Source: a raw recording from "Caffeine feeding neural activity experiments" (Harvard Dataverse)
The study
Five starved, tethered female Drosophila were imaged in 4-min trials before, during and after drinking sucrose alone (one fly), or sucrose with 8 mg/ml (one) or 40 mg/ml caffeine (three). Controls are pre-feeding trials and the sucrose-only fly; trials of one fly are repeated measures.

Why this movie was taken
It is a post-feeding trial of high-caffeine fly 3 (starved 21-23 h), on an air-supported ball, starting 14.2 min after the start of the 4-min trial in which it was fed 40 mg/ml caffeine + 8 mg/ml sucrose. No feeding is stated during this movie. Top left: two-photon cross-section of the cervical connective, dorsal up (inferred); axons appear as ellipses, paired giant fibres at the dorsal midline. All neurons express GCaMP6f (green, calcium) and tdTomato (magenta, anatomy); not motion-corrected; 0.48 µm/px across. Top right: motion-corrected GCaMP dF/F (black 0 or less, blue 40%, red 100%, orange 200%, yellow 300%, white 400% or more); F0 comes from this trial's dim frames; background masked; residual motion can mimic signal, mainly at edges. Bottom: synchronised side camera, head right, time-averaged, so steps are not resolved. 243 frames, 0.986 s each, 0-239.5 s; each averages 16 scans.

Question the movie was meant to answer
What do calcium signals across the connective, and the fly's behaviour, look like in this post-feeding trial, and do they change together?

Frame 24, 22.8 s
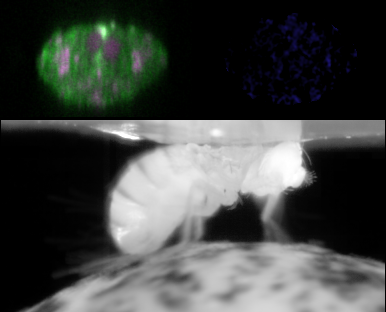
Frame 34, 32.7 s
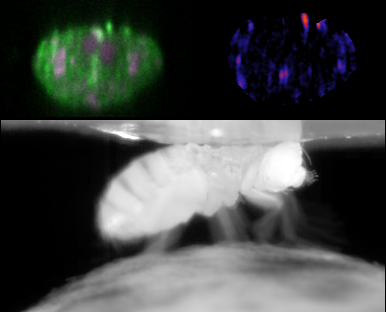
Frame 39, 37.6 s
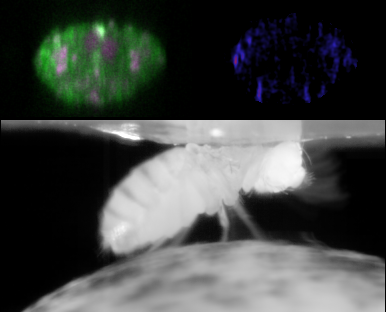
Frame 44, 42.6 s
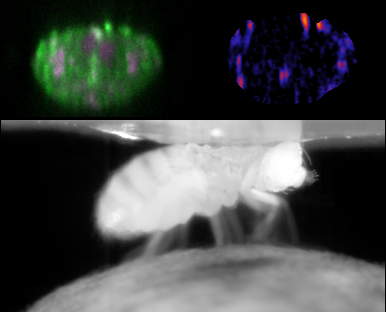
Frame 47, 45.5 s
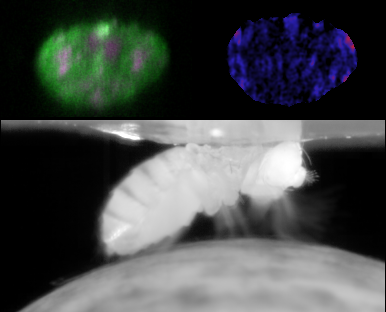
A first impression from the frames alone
Strong bilateral dorsal bursts one to three seconds before some departures. Seen: bursts at 10.9, 39.6, 47.5, 109.9 and 184.1 s begin with legs planted on a still or nearly still ball, show as discrete beads in raw GCaMP, and are followed by leg movement. At 184.1 s tdTomato is unchanged. They precede only about a third of departures, so they are not required. Inference: they may signal one kind of departure (for example after a proboscis event or a failed reach) rather than walking in general. Proboscis lowering or withdrawal is close in time and may be the real correlate. Established from other work: ascending neurons also report behavioural state, so these need not be commands.

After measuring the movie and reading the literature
Dorsal nerve bursts do not predict setting off
In one fly, brief calcium flashes in nerve fibres on both sides of the top of the neck are real, and occur before as well as after caffeine, but they come no closer to the moment of setting off than chance within a pause; they go with lifted front legs, and which movement they follow is not settled.

A tethered fly on a ball stops, plants its middle and hind legs, lifts and rubs its forelegs, and sets off again. The first reader saw strong dorsal calcium bursts late in some pauses and proposed that they mark one kind of departure.

The bursts are real in this fly. A left dorsal bead and two right ones rise together (r about 0.8) and independently of the lateral edges. At the five named frames raw green is 2.2-4.0 times its median and tdTomato 1.2-1.7 times, so tdTomato is not strictly unchanged at 184.1 s, but motion is a poor explanation. In three trials of this fly, 16 of 25 peaks exceed twice the median in raw green; the other nine are weaker. One-second averaging could blur the order of events but not create these beads.

The departure reading is not supported. The left bead bursts 12 times, not five, twice during fast walking. Counted over all frames, bursts can look linked to departure at strict leg thresholds (P=0.004 and 0.039), but pauses are so short that random planted frames do as well: 5 of 6 planted onsets against 79% (P=0.63). Pooled over three trials, 9 of 11 planted onsets precede a departure, with 7.9 expected (P=0.36). Both unfed trials show bursts and no departure link, so caffeine is not needed; one burst falls inside uninterrupted grooming.

What else they follow is less clear than I first thought. An automatic brightness score beside the upper head rose before 17 of 25 onsets, with 5.6 expected (10 of 13 in the unfed trials, P=0.0001), weakening at the strictest cut; but only 17 of 39 such episodes carried a burst. When I scored shuffled camera strips without the calcium panel, head sweeps were no commoner before bursts (6 of 25) than in controls matched for foreleg state (9 of 25). Head sweeping is therefore not established. Lifted forelegs are associated with bursts in two of three trials (P=0.004, 0.022, 0.22). Proboscis lowering was somewhat commoner (15 of 25 vs 9 of 25, P=0.078), mainly in this trial, and remains open, as the reader suspected.

The source reports walking-related fluctuations and late caffeine waves, not this. The nearest paper opened describes ascending neurons tuned to eye grooming, several foreleg behaviours or proboscis extension; head-grooming descending neurons lie mainly ventrally.

Inference: probably foreleg- or grooming-related axons, possibly with a proboscis component: a known kind of signal. Mechanism, identity and exact trigger are untested, and the evidence covers one fly.

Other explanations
(a) Departure signal, about 7%. For: five striking examples; unconditioned P=0.004 and 0.039 at the two strictest thresholds. Against: 9/11 vs 7.92 expected within planted frames (P=0.36), null in both unfed trials, bursts within continuing grooming (cs_001 frame 12) and during walking.
(b) Proboscis lowering, about 20%. For: camera-only blind scoring 15/25 bursts vs 9/25 controls (P=0.078; main 10/12 vs 5/12); earlier unblinded score 0.58 vs 0.30 (P=0.044). Against: unfed 5/13 vs 4/13; only 7 of 14 main-trial pauses with proboscis lowering have a burst. Not separable from grooming here; the reader's suggestion of it stays open.
(c) General vigorous limb movement including walking, about 10%. Explains frames 105 and 228; but only 7 of 17 rubbing pauses have a burst.
(d) Motion artefact, under 3% for the 16 large peaks (green 2.2-4.0 x, red 1.1-1.7 x, three discrete beads); the nine small peaks are less secure.
(e) Caffeine effect: unlikely, bursts present in both unfed trials.

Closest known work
Nearest: PMC10076225 (Chen et al. 2023; passages opened). Ascending neurons encode behavioural states: SS25469 only eye grooming, SS42740 several foreleg behaviours including walking, pushing and grooming, SS31232 proboscis extensions. Same: connective axons with grooming, foreleg or proboscis signals; SS42740-like tuning would fit our mix of pauses and walking (inference, not identity). Differs: identified lines. Left as new: only the brief co-active dorsal bursts in pan-neuronal data of one fly, with no specific behavioural trigger shown.
PMC9605690 (Aymanns et al. 2022; passages opened): about 15% of recorded descending neurons encode head grooming, mainly ventrally; dorsal ones encode walking. The beads here are dorsal.
PMC6197219 (Chen et al. 2018; passages opened): cord imaging in walking and grooming; MDNs active before backward walking. No such bursts in what was read.
PMC8694699 (abstract in search only): periodic sweep/rub switching, about 2 s per bout; behaviour only.
PMC9411199 (source; passages opened): see above.

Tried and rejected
Departure coupling: four leg thresholds, peaks and onsets, circular shifts and random planted frames, pooled: not supported within pauses. Head-sweep specificity: supported by an automatic score, failed in blind scoring. Red-channel check: motion rejected for large bursts. Caffeine: rejected by unfed trials. Proboscis: suggestive, not separable. Cross-fly comparison: not homologous, not used.
Discarded: the pooled and raw-bead numbers of a check used one trial's trace for all three through a coding error; a check repeats them correctly (the blind items were unaffected). Limits: I recognised a few main-movie strips, so blinding was partial; strips covered -2 to +1 frames, the automatic score -3 to 0; thresholds were set after seeing the main movie; P values are uncorrected.
Cannot be run here: full-rate alignment, cell identification, perturbation, homologous axons in other flies.
Processing: one-second averaging and clipping of dF/F at zero could blur order and hide sub-second structure, and the bead touches the mask edge; they could not create the large raw-green rises on both sides without matching red.

